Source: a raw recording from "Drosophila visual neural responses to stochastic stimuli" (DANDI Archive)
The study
The authors image neurons of the motion-detection circuit in the optic lobe of living flies during visual stimulation. They alter ion channel expression in single cell types to ask how the timing of excitatory and inhibitory inputs relates to the speed tuning of the direction-selective T4 and T5 cells.

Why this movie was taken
It is one of many recordings, a control with no manipulation listed; other flies carry RNAi against cacophony or slowpoke in Tm3. Tm3 neurons, excitatory medulla inputs to T4, carry the voltage indicator ArcLight, which dims slightly on depolarisation. One two-photon fluorescence panel (930 nm), in grey. The excerpt is raw frames 631-1410 of 10060, four averaged per frame (about 0.31 s), 0 to 59.69 s at a stated 13 Hz (the series header says 3 Hz, taken as an error). Fast or small voltage signals may be invisible. Stimulus content and times, and scale, are not recorded. Stored frames appear motion-corrected, so black margins and jumps can be artefacts; 323 strongly shifted raw frames were moved back, their lost parts left black. Smoothed by 1 px, fixed contrast, no bleaching correction; the view may be rotated or mirrored. Stripes or uniform flicker are probably stray stimulus light.

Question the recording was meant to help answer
How does Tm3 membrane voltage behave over time during visual stimulation in control flies, for comparison with flies with altered channel expression?

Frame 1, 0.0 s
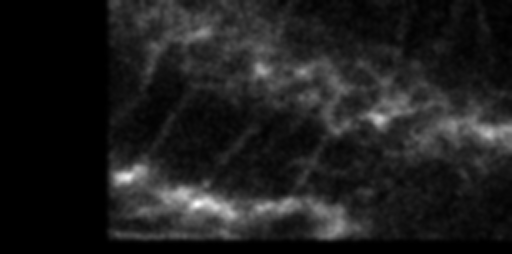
Tm3 neurons are columnar cells of the ON motion pathway. From other work, their medulla dendrites receive input from L1, which releases glutamate and inhibits them. Light increments hyperpolarise L1, lifting that inhibition, so Tm3 depolarises and excites T4 dendrites in layer M10 through acetylcholine. T4 compares this excitation with differently timed inputs, so the speed of Tm3's voltage response could affect T4's speed tuning. Voltage-gated channels such as cacophony (calcium) and slowpoke (calcium-activated potassium) could shape that time course, and this control fly provides the unmanipulated reference.

Here, ArcLight outlines Tm3 membrane in two layered arbor bands, joined by thin, roughly parallel neurites that cross a sparsely labelled gap. These are probably axons of neighbouring columns linking arbors in different neuropil layers, but the frame alone does not say which band is M10. The brightest clumps, including those in the close-up, likely mark densely packed terminals or dendritic branches. Individual cells merge within the bands, while the lower band fades out along its length, probably because its arbors leave the optical plane.

The resting potential cannot be read from one frame, because brightness also reflects indicator expression and membrane density. Depolarisation would appear later as slight dimming within the same arbor.

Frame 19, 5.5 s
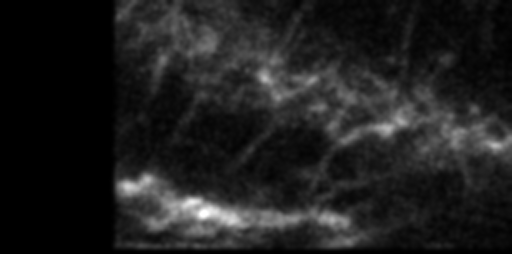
The Tm3 arbors shift relative to the optical plane here, either because the brain moves slightly in the living fly or because the stored frames were placed slightly differently, and this reveals more of how the cells are wired. One neurite, faint at the start, becomes clearer from about 1.8 s. By 5.5 s, after a brief blur at 5.2 s, it can be followed from a bright clump in the upper band, around a bend and across the gap almost to the lower band. This strengthens the idea that such neurites link arbors in different layers. Thin processes also approach the upper band from its far side; they could be fibres toward cell bodies or axons from another arbor layer. Growth on this scale within seconds is implausible.

The arbor at the outer end of the upper band looks dimmer and more broken up, but its shape changes too, and its outermost strip is cut from the image for most of 2.2 to 4.9 s. A change of plane therefore explains this better than ArcLight reporting depolarisation. No voltage response can be separated from these shifts here, and smaller or faster ones could be hidden.

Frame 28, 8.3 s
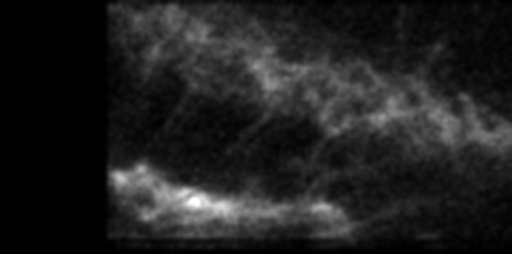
The Tm3 arbors blur or shift briefly twice here, and neither episode reads as a voltage response. At 6.2 s both bands smear and their clumps dim, yet by 6.5 s the same branches return almost unchanged. Depolarisation would dim ArcLight without blurring the cell's outline, so an average of misplaced raw frames is the better explanation. The brain may have jerked, as muscle contractions of the proboscis or gut could make it do, but the image border is doubled at 6.2 s and shifts along with the arbors at 8.3 s, so uneven alignment of the stored frames is at least as likely.

Between 6.5 and 8.0 s the arbors are largely stable, apart from a slight softening at 7.7 s, with no dimming that stands out from small changes in focus. At 8.3 s the bent neurite and its clump fade and the upper band's branches look more even, while the lower band largely keeps its pattern. Thin neurites are the first to be lost when the image blurs or the plane shifts a little, whereas dense arbors still fill it. Tm3 could still be responding, but below what these frames resolve.

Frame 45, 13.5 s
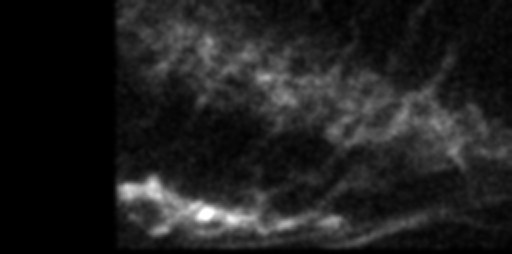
The Tm3 arbors settle into a slightly different optical plane, which reveals more of their wiring but no clear voltage response. First they blur at 8.6 s and at 8.9 s sit crisp but displaced by roughly a fifth of the spacing between the two bands, returning by 9.5 s; the image border shifts as well, so this may be frame placement rather than a jerk of the brain. By 10.2 s the diffuse lower band has resolved into separate clumps and a branch curving around an unlabelled pocket, and this arrangement largely persists. Processes on the upper band's far side become traceable into its arbor, while the gap-crossing neurites nearer the bright clumps have mostly faded by 13.5 s.

A long fibre, only faint earlier, now runs along the outer edge of the lower band and continues beyond it. From other work, Tm axons leave the medulla in bundles through the second optic chiasm toward the lobula (PMC6797552), so this may be an axon or bundle on that route. If so, the lower band could be the deep medulla arbor that includes M10, and the far-side processes could be cell-body fibres, but other layer assignments remain possible.

From 12.6 to 13.2 s the arbors blur together, then largely recover by 13.5 s, again favouring displacement over depolarisation.

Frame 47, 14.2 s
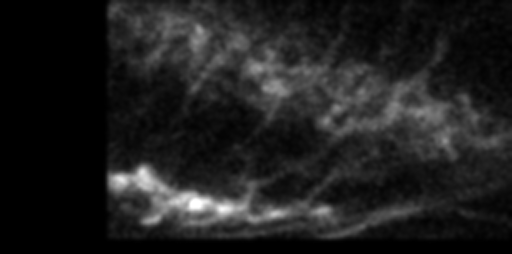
The Tm3 arbors blur once more and come to rest in a plane that recaptures their connecting neurites. At 13.8 s both bands blur and the lower band's brightest clumps lose contrast. By 14.2 s those clumps and the branch around the unlabelled pocket are back almost unchanged, so displacement, whether of the brain or of the stored frames, again explains the loss of contrast better than depolarisation.

The neurites differ from before the blur. One now runs from a clump in the upper band, faintly across the gap, toward a short upright branch on the lower band; another emerges from the upper band nearer its dimmer end. Their return within a second supports the earlier view that they had only left the plane or been blurred out, and strengthens the case that single Tm3 axons link the two arbor layers. Meanwhile, a thin process beneath the opposite end of the upper band fades, as expected if the plane shifted or tilted slightly. No voltage response can be separated from this displacement.

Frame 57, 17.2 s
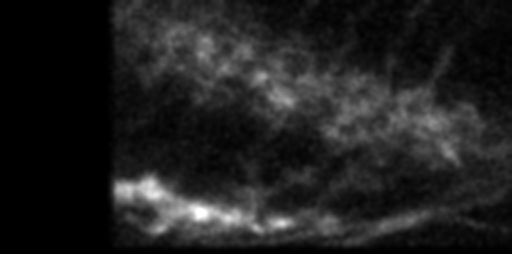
The Tm3 arbors keep being displaced and returning, through brain movement or uneven frame alignment, while the wiring stays the same. At 15.7 s both bands blur and the lower band's brightest clump dims, but by 16.3 s the same clumps and branches are back. By 17.2 s the arbors have softened and shifted again, and the gap-crossing neurites have faded. Because outlines blur along with the dimming, ArcLight gives no separable evidence of depolarisation.

The clear moment at 16.3 s adds to the anatomy. Two oblique neurites rise from the lower band toward the upper arbor, one from the short upright branch, supporting a physical link between the layers. On the upper band's far side, several thin, roughly parallel processes enter at intervals, as expected if neighbouring cells each send a fibre there. From other work, Tm cell bodies lie in the cortex beyond the outer medulla (PMC6797552), so these are probably cell-body fibres, making the upper band the outer arbor and the lower band the likely M9–M10 terminals.

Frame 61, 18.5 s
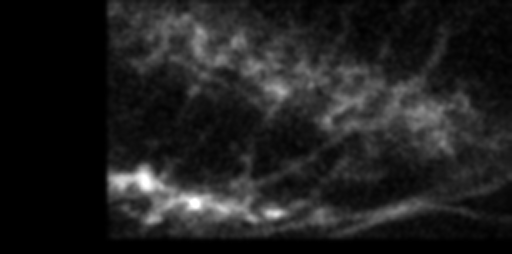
The Tm3 arbors blur once more and settle in a plane where the link between layers can be followed almost end to end. At 18.2 s both bands blur and the lower band's brightest clumps dim; by 18.5 s the same clumps are sharp and bright again, so displacement still explains the dimming better than depolarisation. The arbors and the image border shift by a similar amount along the layer-to-layer direction at 18.5 s, so part of this is probably frame alignment rather than a jerk of the brain.

At 18.5 s an oblique neurite runs from beside the short upright branch on the lower band to the inner edge of the upper arbor, with a shorter one roughly parallel to it. At 17.8 s a different faint process dropped from the upper band's bright clump toward that same upright branch. Neurites of neighbouring cells may overlap there, or one cell may branch; these frames cannot say.

The fibre along the lower band's outer edge now shows at least two strands that diverge beyond the arbor. This favours a bundle over a single axon, consistent with several Tm3 axons heading for the lobula, though their destination is out of view.

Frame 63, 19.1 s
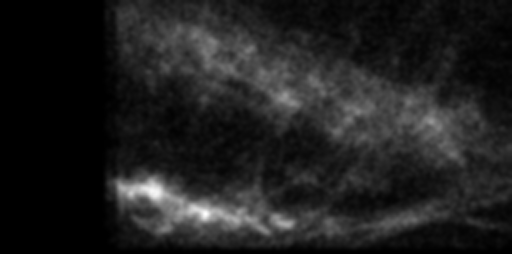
The Tm3 arbors blur again within a second of settling and come only partway back, so this is still displacement, of the brain or of the stored frames, rather than a readable voltage response. At 18.8 s both bands blur and the lower band's brightest clump appears as two adjacent spots. Raw frames averaged at different positions would produce that doubling, whereas depolarisation would dim ArcLight in place.

By 19.1 s the clump is single again but dimmer than at 18.5 s. The lower band has largely regained its pattern, with its branch now curving more completely around the unlabelled pocket, while the upper arbor stays soft and the long oblique neurite has faded from the gap. The two layers may therefore have tilted or moved unequally relative to the optical plane.

The strands beyond the lower band still diverge at 19.1 s. Because they also diverged when the arbors were sharp, motion doubling is unlikely to explain them, which supports a fibre bundle.

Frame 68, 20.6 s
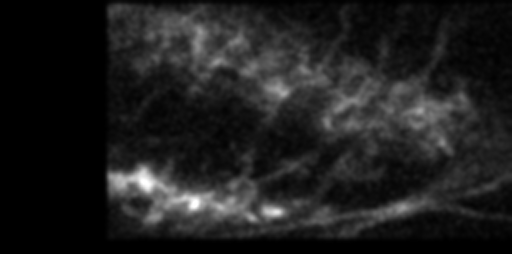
The Tm3 arbors settle, slip once more and settle again, ending in one of their clearest planes so far. They sharpen slightly at 19.4 s, soften from 19.7 to 20.0 s, then recover by 20.6 s with the same clumps and unlabelled pocket in the lower band. At 20.3 and 20.6 s the arbors and the border of their image shift together by nearly the same amount, out and back, so uneven placement of the stored frames explains this better than a moving brain. Outlines and brightness change together, so ArcLight still gives no separable voltage response.

At 20.6 s the upper band resolves into a mesh of fine branches, and at least three separate processes enter from its far side, supporting the reading of cell-body fibres. A faint process also descends from its bright clump toward the lower band's upright branch, repeating the path seen at 17.8 s, while two oblique neurites cross part of the gap nearby.

Strands along the lower band's outer edge converge, run together, then part. Tm3 axons could be bundling there before separating toward the lobula, known to be reached through the second optic chiasm (PMC6797552), but strands overlapping in depth would look similar.

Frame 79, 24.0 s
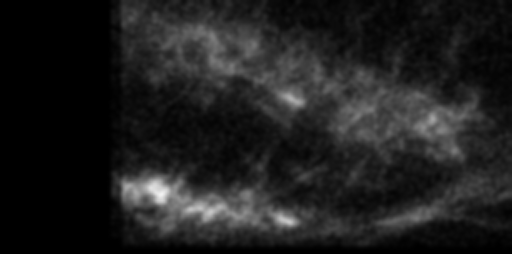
The Tm3 arbors stay comparatively still for almost three seconds, apart from a softening at 21.5 to 21.8 s, and reveal more of their repeating wiring. By 23.4 s two oblique neurites and the upright branch cross parts of the gap, and a thinner process rises beside the lower band's brightest clump. Such spaced, roughly parallel links, with several fibres again entering the upper band's far side, fit neighbouring Tm3 cells running along the column axis. From other work, Tm3 cells spread over several columns and cannot be assigned to one each (PMC5435463), so the links cannot be counted as columns, and no cell can be traced throughout.

The second bright clump in the lower band fades from about 22.2 to 23.4 s while nearby outlines stay fairly sharp. Local depolarisation could dim ArcLight this way, but the neurites in view change too, so slow drift in depth is more likely.

At 23.7 s comes the strongest disruption so far: both bands smear, and a compact clump at the lower band's tapering end doubles into two spots, as when raw frames at different positions are averaged. At 24.0 s most fine processes are still blurred or faded. The second clump breaks into a dimmer streak while the upper band's bright clump stands out more, so the plane may have changed unevenly across the layers.

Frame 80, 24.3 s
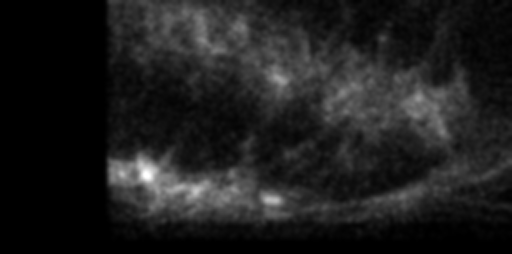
The Tm3 arbors are carried together diagonally, mostly along the layer-to-layer direction, by about a fifth of the spacing between the bands in a third of a second. The image border moves the same way around this time, so the step may come from frame alignment as much as from a jerk of the brain. Both layers move by a similar amount and keep their branch pattern, which means the cells were displaced rather than reshaped.

Brightness changes in opposite directions: the lower band's brightest clump tightens into a compact spot, while the upper band's bright clump dims and spreads. A simple Tm3 depolarisation would be expected to dim ArcLight in both layers, so blurring within the average or a small change of depth fits better, and no voltage response can be separated.

The new plane shows a thin process rising obliquely beside the brightest clump, and fibres on the upper band's far side become easier to see. The outer fibre bundle, broken at 24.0 s, now runs faintly back to the lower band's tapering end. This supports, without proving, the idea that Tm3 axons continue from these terminals toward the lobula.

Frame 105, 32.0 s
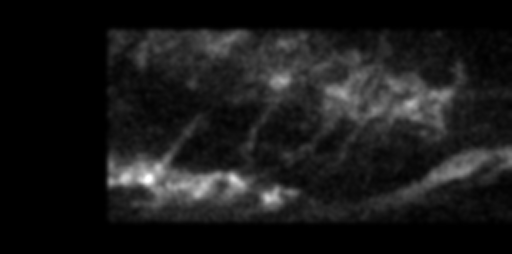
The Tm3 arbors settle and then drift slowly in depth, with no large jerk evident, exposing the clearest set of links between layers so far. Four spaced neurites slant the same way across the gap by 32.0 s. One, a stub beside the lower band's brightest clump at 24.3 s, is traceable much farther from 26.8 s. Another runs from the upper band's bright clump almost to the lower band, confirming the path glimpsed at 17.8 s. This repetition favours separate axons of neighbouring cells over a single branching cell, though Tm3 cells are not strictly one per column (PMC5435463). From other work, Tm3 branches in M1–M5 and M8–M10, so the sparse gap is probably M6–M7.

From 25.8 to 32.0 s, apart from a partial return at 30.2 s, the outermost strip of the upper arbor and its cell-body-side fibres are cut from the image, so their voltage is unsampled.

The upper band's bright clump dims gradually while the neighbouring arbor sharpens, which fits drift better than shared depolarisation, though local voltage changes cannot be excluded. The outer fibre bundle thickens away from the arbors but fades near the lower band's tapering end, so its continuity with these terminals remains unproven.

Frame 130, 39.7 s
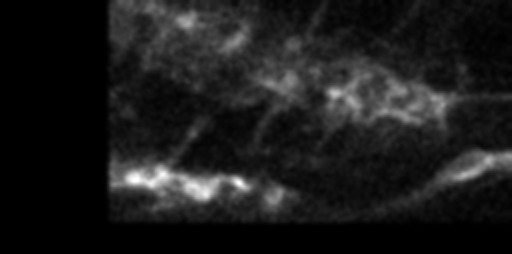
The Tm3 arbors drift slowly in depth again, with only brief softening, and the far side of the upper band comes back into view after 32.0 s as the frame shift relaxes. By 33.2 s several spaced fibres slant in from that side, roughly parallel to the neurites crossing the gap. This shared slant probably follows the column axis and supports separate cell-body fibres of neighbouring Tm3 cells. A thin process leaving the band's outer end sideways, clear by 39.7 s, does not fit that pattern and remains unidentified.

The upper arbor sharpens into a mesh around small unlabelled spaces, which other column neurons' processes probably occupy. In the lower band, the original brightest spot gives way to neighbouring clumps, which brighten from 37.2 to 39.7 s. ArcLight would brighten on hyperpolarisation, but the arbors' pattern changes and two of the four gap neurites fade by 39.7 s while the other two stay traceable, so drift is likelier. The outer bundle's strands also sharpen, though their link to the terminals stays unproven.

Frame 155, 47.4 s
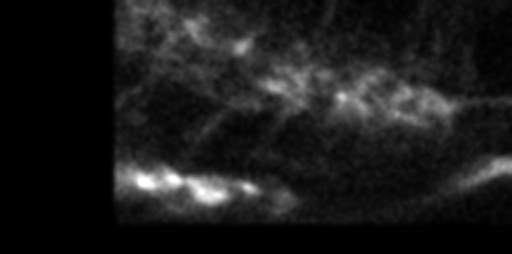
The Tm3 arbors hold nearly the same plane until about 46 s, apart from softening at 42.2 s, so one connecting neurite can be followed across the whole gap. At 40.9 s, and again at 46.2 s, it rises from a bright clump in the lower band and bends into the inner edge of the upper arbor. This is the best single-frame evidence yet that these neurites join the two layers, probably as Tm3 axons. At 44.9 s its middle stays visible while its lower end fades, as expected if it runs obliquely through the optical plane. A roughly parallel process nearby fits a neighbouring Tm3 cell.

At 46.2 s the arbors and the border of their image step sideways together, an alignment step rather than brain movement. By 47.4 s the neurite's lower part has faded and the upper mesh and outer bundle have softened, yet the main lower clumps look fuller and bright. Hyperpolarisation could brighten ArcLight, but blurring and fading elsewhere make a small, uneven depth shift likelier. No voltage response is separable.

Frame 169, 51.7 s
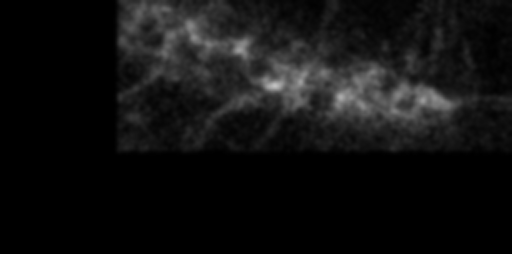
The Tm3 arbors hold their plane until about 51.1 s, apart from a softening at 49.5 s, but the lower layer starts to drop out of the image before it vanishes. At 49.8 s the lower terminals lose about a quarter of their brightness and at 51.4 s about half, while the unlabelled gap beside them dims in the same proportion. That fits one and then two of the four averaged raw frames lacking this area, not hyperpolarisation or depolarisation. At 51.7 s the lower band and outer bundle are missing altogether: image area lost to motion correction, not silenced or vanished terminals, so the lower layer's voltage cannot be read.

The upper arbor keeps its branch pattern and its optical plane, and its mesh looks sharp around an unlabelled space near the outer end. The lost strip equals more than half the spacing between the two bands, far more than any earlier shift, yet nothing changes in depth. An alignment jump in the stored frames therefore explains it better than a lurch of the brain, though a purely in-plane lurch cannot be excluded. The bent neurite and a parallel neighbour remain traceable up to the cut edge, and the far-side fibres stand out more, again fitting repeated cells.

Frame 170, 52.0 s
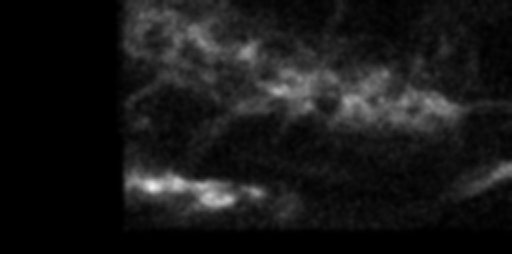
The lower Tm3 arbors and outer bundle return to the imaged field within about a third of a second, confirming that their absence at 51.7 s was lost image area. The same compact clumps come back roughly a fifth dimmer than at 51.1 s, but the unlabelled gap around them is dimmer too, so one of the four averaged raw frames probably still lacked this area. Tm3 voltage need not have changed.

The upper arbor softens at the same moment, and its brightest branches dim slightly, which is the direction ArcLight would take on depolarisation. However, the layer's overall brightness changes by only a few per cent, and its texture changes too: the unlabelled space near the outer end becomes less distinct while another, mid-band, opens more clearly. The bent neurite also fades along its lower part, its parallel neighbour nearly disappears, and the far-side fibres weaken. Averaging raw frames placed at different positions explains this better than either depolarisation or a change of depth.

The outer bundle again fades before reaching the terminals, leaving their continuity unproven.

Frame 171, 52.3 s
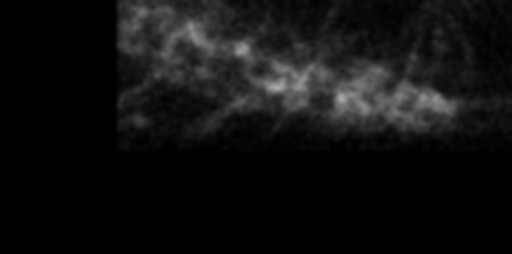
The lower Tm3 arbors and outer bundle drop out of the image a second time, so their voltage cannot be read at 52.3 s. The upper arbor, soft at 52.0 s, is sharp again, and its far-side fibres and inner neurites return as they did at 51.7 s. In both sharp frames the lower layer is missing throughout, whereas at 52.0 s raw frames with and without it were mixed. That mixing, rather than a different plane or depolarisation, best explains the softness at 52.0 s. The brain may have lurched, but an alignment jump in the stored frames fits the unchanged branch pattern better.

The frame adds to the wiring. A thin far-side fibre slants into the middle of the upper arbor, meets a brighter forked branch, and lines up with a thin process leaving the inner edge toward the gap. This could be one Tm3 cell's path from cell-body fibre through its outer dendrites to its axon, although neighbouring cells overlapping inside the arbor could look the same. The unidentified sideways process at the outer end fades, so it may lie at a slightly different depth.

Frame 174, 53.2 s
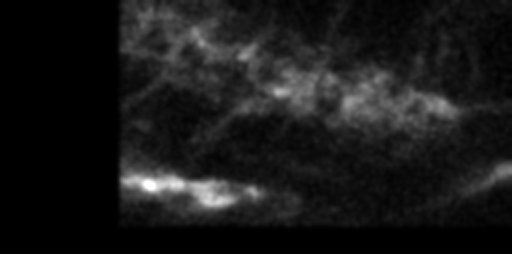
The lower Tm3 terminals and outer bundle stay missing at 52.6 s, then return to the imaged field. The lower clumps come back dim but sharply outlined at 52.9 s, then brighten in place by 53.2 s. Hyperpolarisation would brighten ArcLight this way, but the clumps are at about half brightness at 52.9 s and so is the unlabelled gap beside them. Two of the four averaged raw frames therefore lacked this area, and no change in Tm3 voltage is needed.

The upper arbor blurs during the return and recovers its fine mesh by 53.2 s, with the terminals still in view. Its sharpness is therefore not tied to the displaced position; it is lost whenever raw frames with and without the lower layer are mixed. The plane before and after the return matches closely, so a jump in frame alignment remains likelier than a brain that lurched and sprang back.

The bent neurite is again traceable partway across the gap, and the sideways process at the outer end returns faintly, while the far-side fibre and forked branch fade. Such small differences could be slow depth drift, and the possible single-cell path stays unconfirmed.

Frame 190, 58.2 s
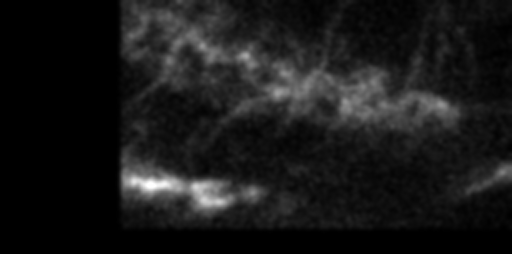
The Tm3 arbors stay in place for most of five seconds, and slow drift in depth probably accounts for most of the change. In the lower band, the brightest terminal clump stays compact and bright until about 57.5 s, then looks spread and about a quarter dimmer at 57.8 s. The unlabelled gap dims in the same proportion, so one of the four averaged raw frames probably lacked this area. By 58.2 s the clump is bright again but drawn out into a streak, while its neighbour has changed from a filled patch into folded strands. Depolarisation could dim ArcLight, but it would not redraw the terminals' outline or dim the empty gap, so no voltage response is separable.

The drift brings cell-body-side fibres into view. By 58.2 s one meets a curved branch in the middle of the upper arbor, and several approach its outer end, supporting repeated Tm3 input. The sideways process there fades, again suggesting a different depth.

The bent neurite appears to divide into two faint strands within the gap at 57.2 s, still hinted at 58.2 s. It may therefore include two neighbouring axons or a branch, so my earlier reading of a single connecting neurite is less secure.

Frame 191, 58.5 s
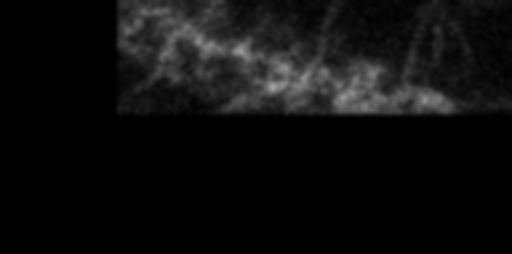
The lower Tm3 layer drops out again and more of the image is lost than before, leaving nothing beyond the inner edge of the upper arbor. The lost strip is nearly as wide as the spacing between the two bands. The lower terminals, outer bundle and most of the gap are unsampled, so terminal voltage cannot be read. Only the root of the bent neurite remains, leaving its possible division unresolved. The upper arbor keeps the same optical plane, so an alignment jump in the stored frames is likelier than a brain lurch of that size.

The arbor also keeps its branch pattern and its brightness, with no uniform dimming to suggest depolarisation. Its far-side fibres look crisper. The middle one now runs into the arbor and continues along a brighter branch, supporting the possible cell-body-fibre-to-dendrite path from 52.3 s, though its exit toward the gap is cut off.

Near the outer end, three fibres spread toward the arbor and converge away from it, so "roughly parallel" was too simple there. Cell-body fibres from neighbouring Tm3 cells could gather this way, but overlap in depth could look similar.

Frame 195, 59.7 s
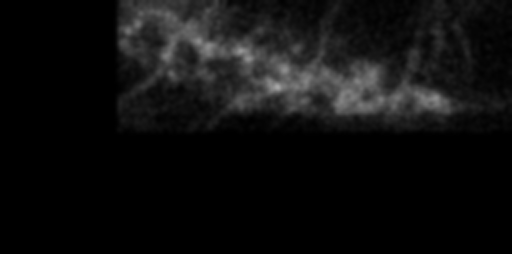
The lower Tm3 layer stays outside the image for about a second, longer than before, and the lost area only begins to shrink at 59.7 s. From 58.5 to 59.4 s the cut edge does not move at all, and the upper arbor stays in the same plane. A fixed alignment offset explains that better than a brain held aside by a sustained muscle contraction or change of posture, though the cause is out of view.

The partial return uncovers a strip of sparsely labelled gap, so the upper Tm3 arbor really does end at a sharp inner edge. Two neurites leave it at a similar slant: the bent neurite's root now reaches into the gap, and a spaced neighbour sharpens, again fitting axons of neighbouring Tm3 cells. The root looks single there, but its possible division farther on is still hidden.

The middle far-side fibre still meets the arbor, but the brighter branch continuing from it blends into the mesh, leaving the single-cell path unconfirmed. The three converging fibres persist, so that arrangement is not a one-frame blur.

The upper arbor's mesh fluctuates without sustained, uniform dimming. The excerpt therefore ends with no separable Tm3 voltage response, and terminal voltage remains unsampled.

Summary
From other work, Tm3 neurons depolarise to light increments and excite T4, so their voltage time course could influence T4's speed tuning. ArcLight here shows two arbor layers, probably the outer dendrites and the deep arbor with M9–M10 terminals, joined by spaced, slanting neurites that are probably axons. These links are plain at 0.0 s, repeated at 32.0 s, and one could be followed across the gap at 40.9 and 46.2 s. They suggest neighbouring cells, but Tm3 spans several columns and is not strictly one per column (PMC5435463). Fibres reaching the upper arbor from its far side are probably cell-body fibres. The wiring stayed the same through brief blurs and shifts around 5–24 s, the strongest at 23.7–24.3 s, and slower drift afterwards. The lower layer dropped out of the image partly at 49.8, 51.4, 52.0, 52.9 and 57.8 s and fully at 51.7, 52.3–52.6 and from 58.5 s. Brain movement may contribute, but frame alignment probably explains the large jumps and several of the small ones.

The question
This movie does not answer it. No Tm3 voltage response could be separated, so it gives no time course for comparison with altered flies. Dimming of clumps at 6.2, 12.6, 15.7 and 18.2 s came with blurring and reversed when the arbors sharpened. At 24.3 s the two layers' bright clumps changed in opposite directions, unlike a shared depolarisation. Partial dimming of the terminals between 49.8 and 57.8 s matched equal dimming of the unlabelled gap, as when raw frames lack that area. In the steadiest stretch, about 33–46 s, both layers fluctuated by about 2%, partly together, with no clear rhythm; the outer bundle shared some of this. That could be imaging noise or voltage, and stimulus times are unknown, so it is not evidence that Tm3 was silent. Stimulus-aligned averaging of stable raw frames would be needed.

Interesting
1. A fibre bundle runs along the lower layer's outer edge, and its strands part beyond it (18.5, 20.6 s). It could be Tm3 axons heading for the lobula through the second optic chiasm, or another cell type labelled by the driver. I am unsure, because it fades before the terminals at 52.0 s. Sparse multicolour labelling or connectome tracing could decide.

2. Near the upper arbor's outer end, three far-side fibres converge away from it (58.5–59.7 s). Cell-body fibres of neighbouring cells may gather on the way to their somata. Confidence is moderate for the arrangement, low for its identity. A depth stack with single-cell labelling would exclude overlap.

3. The slow fluctuations shared by both Tm3 layers at about 33–46 s are the nearest thing to a candidate signal. Voltage spreading through the cells could be shared in this way, but so could changes in illumination or focus, and the outer bundle's share fits either. Confidence that they are voltage is low. A voltage-insensitive reference in the same cells, with recorded stimulus times, would test this.

